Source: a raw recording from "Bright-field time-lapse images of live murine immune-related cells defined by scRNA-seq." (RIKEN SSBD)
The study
Single live mouse cells were filmed without labels, then isolated by an automated cell picker and profiled by single-cell RNA sequencing, which gave each cell its type. One set covers three cell lines (T cell, leukemia, hematopoietic progenitor); another covers primary blood CD4+ T, CD8+ T and B cells.

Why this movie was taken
It is one of many recordings pairing a cell's appearance over time with its sequencing-defined type; it was not chosen for a particular event. This cell was assigned to the leukemia line; the three lines were apparently imaged as a mixture (inferred from the file name). Greyscale bright field, Nikon Ti2-E inverted microscope, 20x objective, one focal plane; brightness is optical contrast and depends on focus, not a reporter. 30 frames, 1 min apart, 0 to 29 min. The field is a 32 x 32 µm crop, enlarged 4x to 0.08 µm per pixel, with fixed contrast and no frames dropped or averaged. The crop appears re-centred on the cell in each frame (inferred), so travel cannot be measured and surroundings may shift. Other cells in view are of unknown type. No treatment is recorded; medium, temperature and substrate are unknown.

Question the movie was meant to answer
What do the shape, outline and internal texture of a single live leukemia-line cell look like over 29 min, and do they change?

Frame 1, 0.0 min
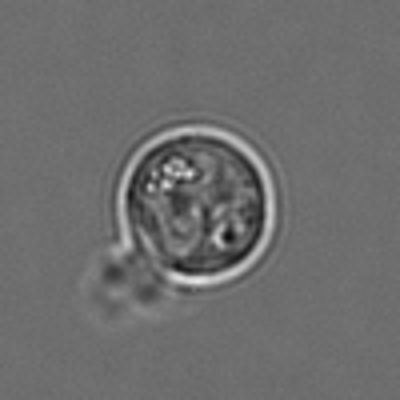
A single mouse leukemia-line cell, about 11-12 µm across, is sitting as a nearly perfect sphere. In blood-lineage cells that grow in suspension, cortical tension from actin and myosin beneath the membrane normally rounds the cell. The nucleus takes up much of the volume, leaving limited cytoplasm for mitochondria, vesicles and lipid droplets. Nothing is labelled, so contrast comes from refractive index and focus. The recording asks whether outline and internal texture stay stable or change over half an hour in a cell later typed by its RNA.

The cell now looks intact: its boundary is smooth and sharply refractile around most of the circumference, and its interior is richly structured rather than pale and emptied, as a lysed cell would be. A tight cluster of highly refractile granules lies near one edge, probably lipid droplets or vesicles grouped in the cytoplasm. Across the cell, a dark spot with a bright crescent could be a vacuole or a dense inclusion at a different height. Faint curved contours between them may mark the nuclear edge, but it cannot be traced securely.

At one side the rim is interrupted by a blurred, lobed body. It could be membrane blebs or a protrusion out of the focal plane, or attached debris or cell fragments; its behaviour over time may distinguish these.

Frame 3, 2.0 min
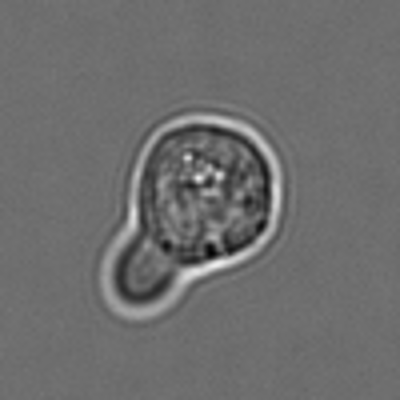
The leukemia cell pushes out a single blunt protrusion and shifts toward it: judged against faint fixed marks in the background, its trailing edge has advanced about 2.5 µm in the lobe's direction since the start. The lobe's cytoplasm looks continuous with the body through a broad neck, and the rim runs unbroken around it, so the blurred object seen earlier is most likely this same protrusion out of focus rather than attached debris. The lobe looks longer at 1 min and shorter and rounder at 2 min, but tilting into the focal plane could explain part of that.

Its smooth, almost granule-free interior suggests a large bleb: cortical actomyosin squeezes the cytoplasm, and fluid bulges out where the cortex is weak or detached from the membrane. A faint line across the neck may be remaining cortex that holds organelles back. A blunt pseudopod is also possible. A uropod is less likely because the lobe leads rather than trails, and one lobe does not indicate apoptosis.

The body has lost its spherical shape, flattening beside the neck, while the granule cluster moves inward and loosens and the dark inclusion ends up against the rim. Cytoplasmic flow or rotation of the cell could do this.

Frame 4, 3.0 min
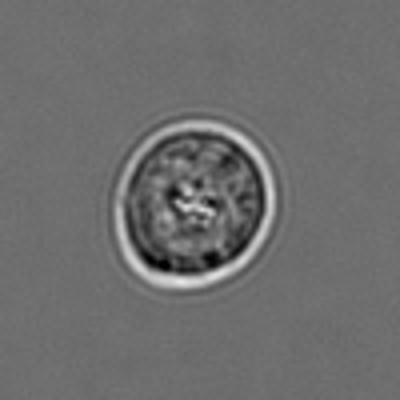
The leukemia cell has lost its protrusion within a minute and rounded up again, partly by drawing the lobe back and partly by moving its body into it. Against the fixed background, the tip recedes about 2 µm while the trailing edge advances about 2 µm the same way, so roughly half of the shortening is the body catching up. The rim now closes smoothly where the neck was, leaving only a slightly flattened edge. No separate fragment lies nearby, and the body is slightly wider, as expected if the lobe's cytoplasm joined it, though focus also affects its apparent edge.

This speed fits a bleb: in other cells, actin reassembles beneath the bare membrane and the cortex retracts over about 1-2 min (PMC4632591). A pseudopod that the cell fills as it advances would look similar. The lobe could also have swung above or below the body, but two dark inclusions remain near the former neck in roughly the same arrangement, which argues against a large rotation.

The refractile granules now sit closer together near the cell centre, perhaps carried by returning cytoplasm, although refocusing could tighten their appearance. The intact rim and rich texture give no sign of lysis.

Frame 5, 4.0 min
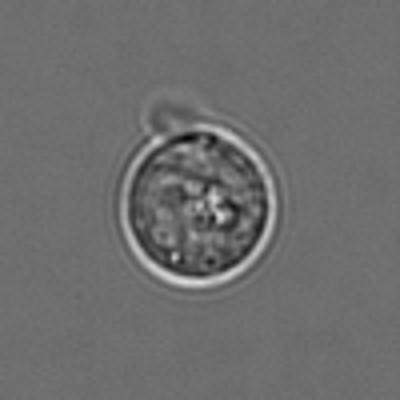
The leukemia cell has a second lobe, most likely a new bleb or pseudopod, while the rest of its body tightens into a nearly perfect sphere. The lobe is pale, about 4 µm wide and without visible granules, and it interrupts the refractile rim where it joins the body. It lies about a third of the way around the cell from the first, so the cell has opened a new protrusive site rather than reusing the old one. The body keeps almost the same width and its flattened edge is gone, which fits even cortical tension squeezing fluid out through another weak site. The cell barely travels this minute, less than 1 µm.

One dark spot that marked the former neck region keeps nearly the same position, while the other is no longer dark, perhaps through a change of focus. The persistent spot weakly argues against the old lobe simply swinging around in the plane. A tilt from above or below the body, or attached debris, remains possible, so the fate of the first lobe is not certain.

The central granules have spread and shifted sideways, perhaps with cytoplasmic flow. The intact rim and dense interior still argue against lysis.

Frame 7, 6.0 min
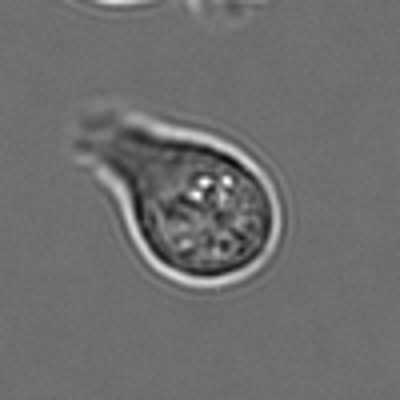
The leukemia cell has polarised into a pear shape and begun to migrate, with the second lobe drawn out at its front. Against faint fixed marks in the background, the body has moved about 6 µm broadly toward this lobe in two minutes, and the rounded end has followed. The lobe is therefore probably a leading protrusion, not a trailing uropod. Because the track depends on the background pattern, small steps are uncertain, but this distance is well above its error.

Most of the shape change came in the first minute, when the rim opened into a neck; over the next, the neck became longer and more tapered. The rim runs continuously along both sides of the neck, so attached debris no longer explains this lobe. A simple bleb also fits less well, because it would usually swell from a narrow base and leave the body round. Here the body itself tapers, suggesting that actomyosin has reorganised the whole cortex, with a pseudopod or stable bleb in front. The blurred, forked tip lies at another height, possibly touching the substrate.

The neck's cytoplasm is almost granule-free, while the refractile granules form a cluster in the body, so organelles are apparently not filling the front. The intact rim still argues against lysis.

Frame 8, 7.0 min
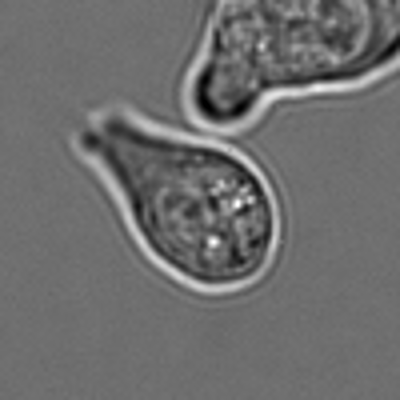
The leukemia cell keeps migrating with its tapered end in front, and the taper now extends deeper into the body, turning the pear into a teardrop. The body advances about 2 µm in this minute while the tip reaches 3-4 µm farther, so the cell is lengthening as well as reshaping, although part of the gain is the tip coming into sharper focus. Persistence over several minutes, with the body following, weakens the case for a simple, transient bleb and fits a pseudopod or stable leading bleb. The tip is still forked, perhaps with small membrane projections.

The refractile granules gather toward the blunt rear, away from the neck, while curved contours appear on the neck side, possibly part of the nuclear edge. Organelles may be sorting along the axis of travel, although the finer, more numerous spots also suggest a different focal depth.

A neighbouring cell of unknown type now brings a blunt lobe against or very near the flank. This cell's own step is too small to account for that, so the neighbour must have moved or extended by several micrometres. The two rims stay distinct, and no clear dent marks the meeting point, so adhesion or signalling cannot be inferred.

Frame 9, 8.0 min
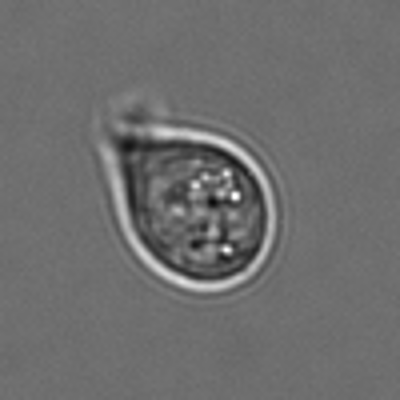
The leukemia cell catches up with its own front: the rounded rear advances about 3 µm while the sharp tip moves on by less than 1 µm. The long neck therefore shortens to a corner and the body broadens, with the cell about 2 µm shorter in outline, because cytoplasm is being carried forward into the taper, not because the front is withdrawn. Contraction at the rear is a likely cause, but no marker reports it. A faint lobed shadow still lies beyond the corner, bent to one side, so the front extends farther at another height. One pole has now led the cell for several minutes, which fits a pseudopod or stable leading bleb better than a uropod, but its shape is clearly not fixed.

The refractile granules loosen from their cluster near the blunt end into an arc closer to the cell centre, which weakens the idea of stable organelle sorting along the axis. The curved, possibly nuclear contours are harder to follow, perhaps through rotation or refocusing.

The neighbour is now at least several micrometres away. Without a visible tether or lasting distortion, any contact was probably brief and weak.

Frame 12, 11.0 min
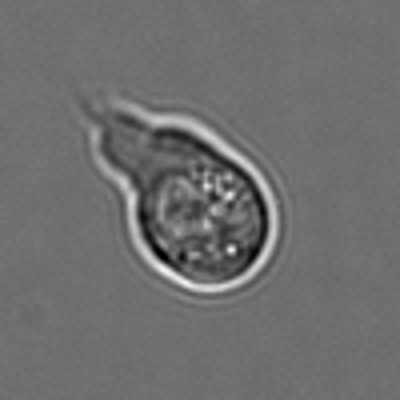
The leukemia cell keeps crawling toward the same pole and extends its front again. Its body advances about 7 µm in three minutes, so the rounding seen at 8-9 min was never a loss of polarity. At 9 min the body is a little rounder, with only a narrow, out-of-focus knob in front. Within the next minute a broad, angular extension with a pointed tip comes into view, and by 11 min it has become a tapered neck merging smoothly with the body.

The angular, uneven outline at 10 min is unlike the smooth dome of a pressure-driven bleb. It suggests a pseudopod made of actin-rich folds; in neutrophil-like cells, pseudopods are built from thin, free-standing sheets (PMC5614560). Because the protrusion leads the moving body, a uropod is unlikely. Some of the apparent regrowth could be the tip tilting back into focus.

Cytoplasm in the neck stays pale, while the refractile granules remain in the body, mostly along one flank. A rounded contour at the neck's base is clearer now, possibly the nuclear edge or a large vacuole. If it is the nucleus, it stays behind the neck, perhaps because it is too large or stiff to enter.

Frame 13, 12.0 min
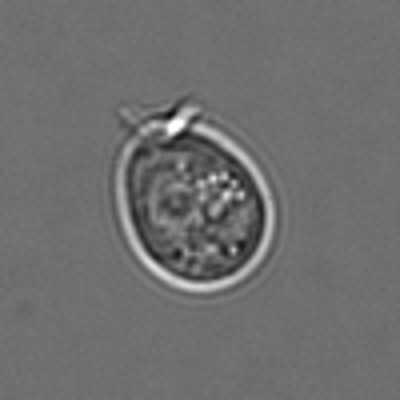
The leukemia cell stops migrating and pulls its neck back into the body within a minute, probably as cortical actomyosin contracts and cytoplasm flows back. The front recedes about 2-3 µm while the rear stays where it was, so this time the protrusion is truly withdrawn rather than overtaken by the body. The body becomes a slightly broader egg shape and the tapered neck is gone. The refractile granules stay along the same flank, and the dark and bright inclusions at the blunt end keep their places, so the cell has not simply rotated or tipped the neck out of view.

The former neck pole keeps two narrow projections, one strongly refractile, a few micrometres apart. They could be membrane folds seen edge-on, gathering surface left over from the neck, or actin-rich ruffles. Their persistence suggests this pole remains distinct.

The rounded internal contour also persists, now around a darker centre. At about 4-5 µm it is small for the whole nucleus, so the suggestion that a stiff nucleus was held behind the neck weakens; it may be a nuclear lobe, nucleolar region or vacuole.

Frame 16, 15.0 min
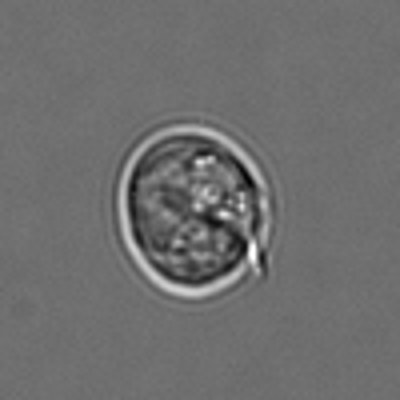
The leukemia cell keeps a compact, slightly oval body and stays in place, drifting less than 1 µm in three minutes, while its surface projections shift around the periphery. Activity is now confined to small parts of the cortex and no longer carries the cell along. The paired projections disappear from the rim by 13 min; a small knob appears nearer the granule-bearing flank at 14 min, then a narrow spike beyond it at 15 min. The site has moved about two-fifths of the way around the cell, while the granules stay on one flank and a dark inclusion stays near the blunt end, arguing against rotation of the whole cell.

The idea that the former neck pole stays distinct therefore weakens. One actin-rich membrane fold may be sweeping across the surface, or separate folds may form and collapse in turn. A strong dark-bright edge over the granule side at 13 min, and a line running inward from the spike at 15 min, could be such a fold lying above or below the body. An internal cleft is also possible, but a single focal plane cannot distinguish them.

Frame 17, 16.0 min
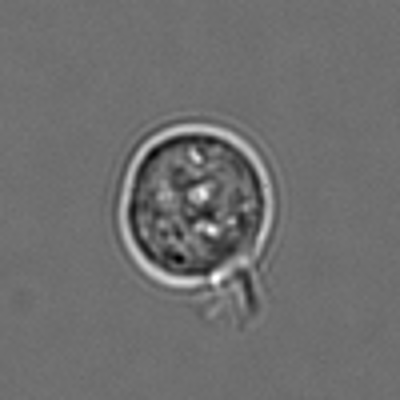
The leukemia cell now extends a thin, sheet-like protrusion about 5 µm long, while its body tightens from an oval towards a sphere. Its base is several micrometres wide and begins beside the site of the previous spike, so the spike may have been the same membrane fold seen edge-on. The dark line that ran inward from it has gone as the sheet appears outside the body. This supports a fold lying over or under the cell that swung outward, and weakens the internal-cleft idea.

The sheet is faint, with one sharp, straight edge and a ragged end, unlike a pressure-filled bleb. It is probably an actin-rich ruffle or lamella, although a partly out-of-focus uropod could look similar.

The granules near the centre now appear as fewer, larger spots, perhaps through cytoplasmic mixing or refocusing. One bright granule near the opposite rim and a dark inclusion on the sheet's side nearly keep their places, arguing against a large rotation.

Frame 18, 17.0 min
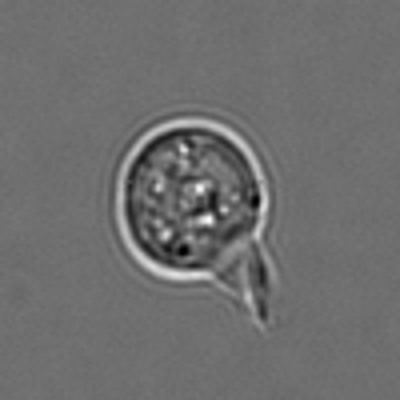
The leukemia cell gathers its sheet into a pointed, pleated protrusion that is now clearly continuous with the body. The rim, which still crossed the base a minute ago, now runs out along both sides, and the ragged end has become a tapered tip. Reach increases only slightly, to roughly 6 µm, so the cell is mainly reorganising membrane it had already extended, although a tilt into focus could contribute.

Straight edges and a lengthwise ridge still favour an actin-supported fold over a pressure-filled bleb. The tapered base resembles the earlier necks, so those may also have been partly folded sheets. Unlike them, this protrusion does not lead the cell anywhere: the body shifts by less than half a micrometre, perhaps because the sheet has no grip on the substrate. A faint boundary crosses the base, with pale, granule-free material beyond it, perhaps where cortex or dense cytoplasm excludes organelles.

The central granules and lower dark inclusion nearly keep their arrangement, so the body has not rolled. A new dark spot against the rim beside the base could be a vesicle brought into focus.

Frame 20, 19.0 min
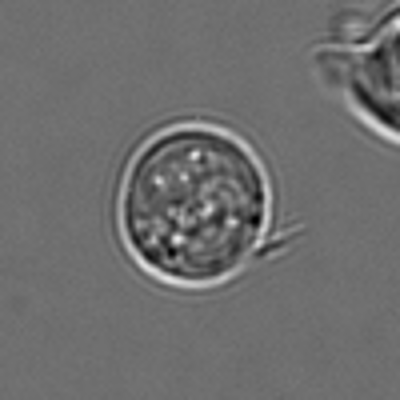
The leukemia cell takes most of its pleated protrusion back into a rounder body, leaving a thin membrane fold about 4-5 µm long. At 18 min the protrusion is already a shorter, blurred stub on a broad shoulder, as if its base were merging with the body. By 19 min the shoulder is gone, and two fine parallel edges project from the old base, pointing roughly a right angle away from the former tip.

Cortical tension probably returns cytoplasm to the body while an actin-supported sheet persists and swings to lie edge-on. Collapse of the old fold and growth of a new one beside it would look similar at one frame per minute.

The dark inclusion on the lower side and the one at the rim roughly keep their places, so the body has not rolled, and the latter now looks like a persistent organelle or vesicle. Curved contours inside may be nuclear edges or defocused granules.

A neighbour of unknown type also carries an angular, sheet-like extension, but about 9 µm separate it from this cell's rim.

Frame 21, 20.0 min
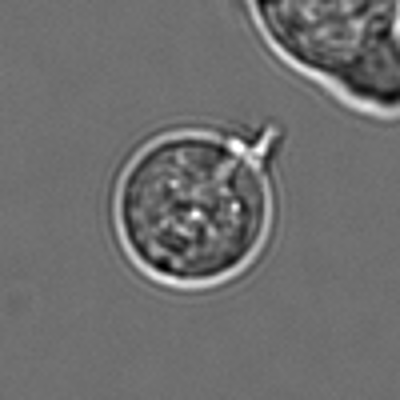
The leukemia cell shifts its surface activity to a new site while the body rounds from a slight oval to almost a circle. The parallel-edged fold vanishes and the rim seals smoothly where it stood. Within the same minute a short, highly refractile projection, about 2-3 µm long, appears roughly a fifth of the way around the cell. The lower dark inclusion stays near its place, so simple in-plane rotation cannot have carried the fold there. Collapse of one actin-rich fold and growth of another, or a fold sweeping around the cortex, would both fit.

The bright spots flanking its base suggest bunched or crumpled membrane. Beneath it lies a smooth, granule-free wedge with a dark inner border, perhaps organelle-poor cytoplasm or part of a fold lying over the body.

The inclusion at the rim is no longer recognisable, so it is a weaker landmark than I suggested, and some tilting is possible. The projection points toward a neighbour, but a gap of several micrometres remains, giving no evidence of contact or attraction.

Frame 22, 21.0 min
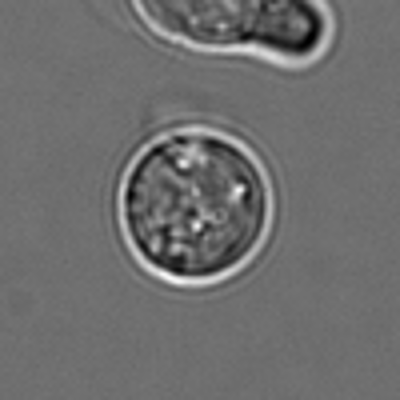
The leukemia cell clears the sharp projection from its edge within a minute and closes its rim into an almost perfect circle, about as wide as before. Cortical tension probably holds the sphere while the actin-supported fold collapses or moves out of the focal plane. Full withdrawal is not certain: a faint, defocused shadow roughly 5 µm wide now lies just outside the rim, about a sixth of the way around from the old base. It could be the same fold swung to another height or a new, thin one.

The granule-free wedge and its dark border vanish with the projection, favouring a fold lying over the body rather than a lasting organelle-poor zone. The central granule, another near the flank and the lower dark inclusion shift only about 1 µm, arguing against a large rotation. New bright spots beneath the rim beside the shadow may be granules or crumpled membrane.

The neighbour keeps a blunt lobe, but a clear gap remains.

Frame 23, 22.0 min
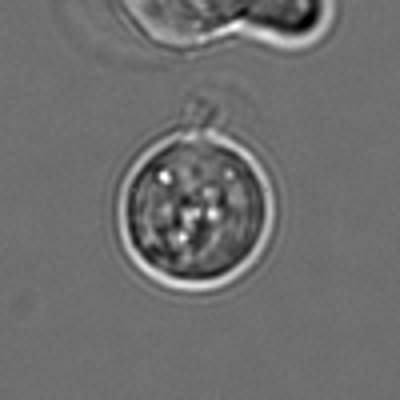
The leukemia cell brings a thin membrane protrusion into view at almost the same site as the faint shadow a minute ago, so that shadow was probably a real fold lying out of focus. The projection is about 2-3 µm long, with fine dark streaks, and the rim breaks at its narrow base. A fainter arc beyond it may be the edge of a wider sheet at another height. Streaks without a smooth dome favour an actin-supported, pleated fold over a bleb. Growth and tilting into focus would look alike.

The body stays nearly circular and about as wide as before, so the cortex keeps its tension and little cytoplasm enters the fold.

The bright spots beneath this part of the rim have cleared, leaving smoother cytoplasm, which fits crumpled membrane unfolding outward or granules drifting away. More granules are now sharp near the centre, and the lower dark inclusion is less distinct, so some tilting or refocusing is likely. The neighbour remains separated by a few micrometres.

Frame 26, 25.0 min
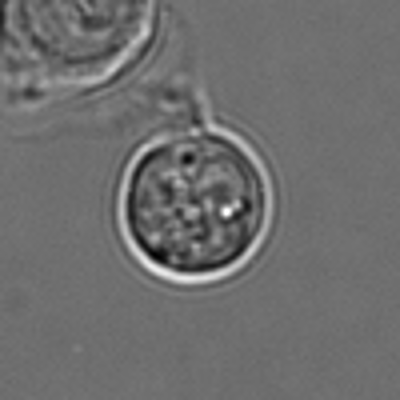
The leukemia cell keeps one protrusive pole working for several minutes, repeatedly remodelling a thin membrane sheet there. By 23 min the refractile rim opens across about 4-5 µm as a faint sheet appears, with a streaked edge roughly 5 µm long. At 24 min its base narrows, several streaks fan outward and the body tapers toward it. By 25 min the body is nearly round again, leaving one straight edge and a small dark-bright knob. Actin-supported pleats probably gather and bend while cortical tension first reshapes, then rounds, the body, although tilt could alter the apparent sheet.

A bright granule pair near one flank stays nearly in place from 23 min, arguing against rolling. The dark spot newly sharp beneath the base could be a vesicle or vacuole, or an inclusion coming into focus.

A neighbour of unknown type now lies about 6 µm away, with a faint veil, probably its own lamella, spanning much of the gap. The two cells' extensions may touch or overlap at different heights, but no deformation or tether demonstrates adhesion.

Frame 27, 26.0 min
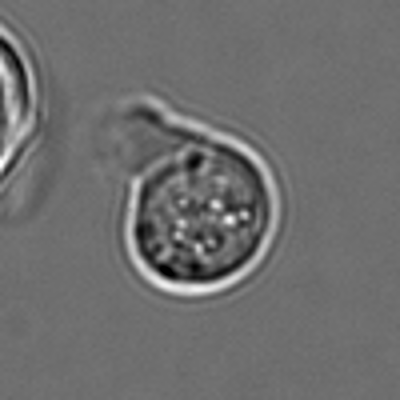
The leukemia cell spreads its gathered protrusion back into a broad sheet from the same pole. The rim on one side now sweeps straight off the body into a ridge about 6-7 µm long, while a faint veil, about as wide at its base, fills the space beside it. The ridge is probably the sheet's actin-supported edge, folded or seen edge-on. It leans well over from the previous minute's straight edge, so the fold has either swung or unfolded, with tilt possibly adding to the effect.

A weak boundary still crosses the base, and the granules stay behind it, so the sheet apparently takes in little organelle-rich cytoplasm. The dark spot beneath the base, the bright granule pair and the lower dark inclusion keep their arrangement, which argues against rolling and makes the dark spot a more convincing persistent vesicle or inclusion. Sharper granules elsewhere may reflect focus.

The neighbour is now clearly separate, with no visible tether, so any contact between the two extensions was not lasting.

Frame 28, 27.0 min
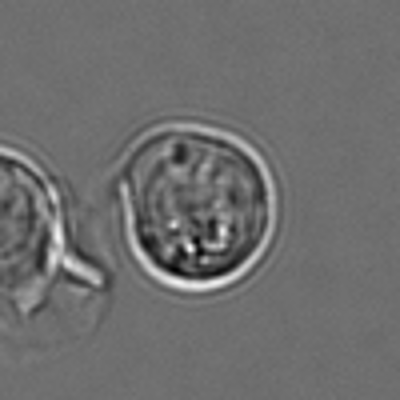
The leukemia cell takes its broad sheet back into a rounder body within a minute, with the long ridge gone and the rim curving over its former base. Cortical tension probably pulls the base inward while the actin-supported fold collapses, though some of it may have tilted out of focus. Closure is incomplete: the two ends of the rim leave a gap of about 1-2 µm, with a faint line trailing outward, so a thin remnant probably persists at this pole.

The dark spot keeps its place near the old base, but a pale, granule-free band now separates it from the rim, as if organelle-poor cytoplasm from the sheet's base had joined the body. The refractile granules gather on the opposite side and the bright pair is no longer recognisable, which fits cytoplasmic flow, although partial tilting or refocusing is possible.

A neighbour of unknown type now shows a rod about 3-4 µm long beside a thin veil, probably a fold and its lamella. Its rod stops short of this cell, giving no evidence of adhesion.

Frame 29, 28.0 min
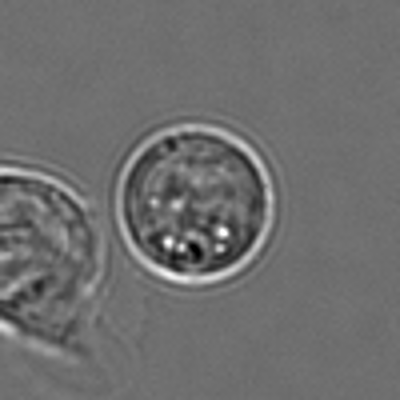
The leukemia cell completes its withdrawal and becomes an almost perfect sphere about 12 µm across, within a few tenths of a micrometre of its width at the start. The gap in its rim has sealed, and no trailing line or shadow remains outside it. Cortical tension has probably drawn in the last of the fold, leaving no protrusion in view, although a thin sheet above or below the body could go unseen. Since earlier round phases lasted only a minute or so, this may be another pause.

The dark spot near the old base shifts just under 1 µm outward to lie against the rim, so it can move within the cytoplasm. Refractile granules stay on the opposite side, now as separate round spots around a dark, ringed body that could be a vacuole. Their similar arrangement argues against a large roll, while their sharper look suggests some refocusing.

The neighbour now lies within about 1-2 µm, its rod no longer visible. The leukemia cell's rim stays undented, giving no evidence of firm contact.

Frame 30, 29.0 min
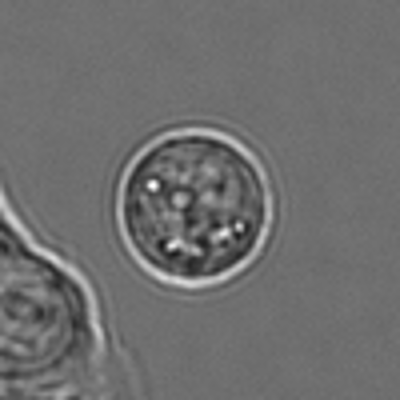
The leukemia cell stays a sealed sphere about 12 µm across for a second minute, the first time in the movie that consecutive frames show no protrusion. Cortical tension is probably even around the cell, with no actin-supported fold being pushed out in view, and the cell has shifted less than 1 µm. One further minute cannot separate lasting quiescence from a longer pause.

The interior keeps moving beneath this quiet surface. The refractile granules remain mostly on the same side, but some shift by about 1-2 µm, and the dark spot at the rim and the dark, ringed body are no longer distinct. Cytoplasmic mixing, slight rolling or refocusing would all fit, so the ringed body is less secure as a vacuole. The intact rim and dense texture still argue against lysis.

The neighbour, its flank still edged by a thin veil, lies about 4 µm away. Neither a tether nor a dent in the leukemia cell remains, so its close approach left no sign of adhesion.

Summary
This leukemia-line cell first migrates, then stops and remodels its surface in place. Faint fixed marks in the background allow its travel to be estimated despite the re-centred crop. It began as a sphere about 12 µm across with a blunt, bleb-like lobe and moved about 5 µm toward that lobe by 3 min, when the lobe was partly withdrawn and partly overtaken by the body. A second lobe appeared at 4 min about a third of the way around. The cell became a pear, then a teardrop, and travelled about 18 µm, roughly 2.6 µm/min, broadly toward the tapered end until 11 min. That end was therefore probably a leading pseudopod or stable bleb, not a uropod. At 12 min the neck was pulled in and travel stopped.

From 12 to 25 min the body ended within about 1 µm of where it began, while thin folds or sheets, probably supported by actin, formed, pleated and collapsed within minutes. By 28-29 min the cell was a sealed sphere of its starting width. Refractile granules rearranged throughout but mostly stayed in the body. The persistent rim and dense interior gave no sign of lysis.

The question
The movie answers it well for outline, less so for texture. Shape changes repeatedly and largely reversibly, from a sphere with one lobe (0 min) to a teardrop (7 min), a round body with a sheet or fold (16, 22 min) and a smooth sphere (29 min). The interior stays dense and granular, but its pattern is almost remade each minute: the median frame-to-frame correlation is about 0.2, against about 0.9 in a motionless cell of the same line. Imaging noise therefore does not explain the change, but one focal plane cannot separate organelle movement from rotation or refocusing, and the nucleus is never traced securely. Of three other recordings of this line, two show cells that move and reshape and one a sphere that hardly changes, so this behaviour is neither unique nor universal. This is too few cells to distinguish the lines.

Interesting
1. The cell travels while its whole body tapers (4-11 min) but not while it makes local folds (12-25 min). Losing grip on the substrate, or losing a front-rear contractile axis, could uncouple protrusion from movement. The travel and its end are fairly certain, the cause is not. In chronic lymphocytic leukemia cells, polarised cells also move faster than round ones (PMC7010256). Actin and myosin reporters, mild myosin II inhibition and measured adhesion could test this.

2. Protrusions stay pale while granules remain in the body, often behind a faint boundary (6-11, 17, 26 min). Cortex, or simple thinness, may exclude organelles; neutrophil-like cells build pseudopods from sheets less than 0.75 µm thick (PMC5614560). I am moderately sure of the pattern. Three-dimensional imaging of membrane, actin, lipid droplets and nucleus could test it.

3. After the cell stops, its protrusive site wanders: more than a third of the way around from 12 to 15 min, then back the other way from 19 to 21 min. From 20 to 26 min a neighbour passes around the cell, and the site faces within about 45° of it whenever both are in view. A cue or touch from the neighbour may bias protrusion, or this may be chance in a single encounter. Confidence is low. Uncropped tracking, a polarity reporter and comparison of isolated with neighbouring cells could separate these.

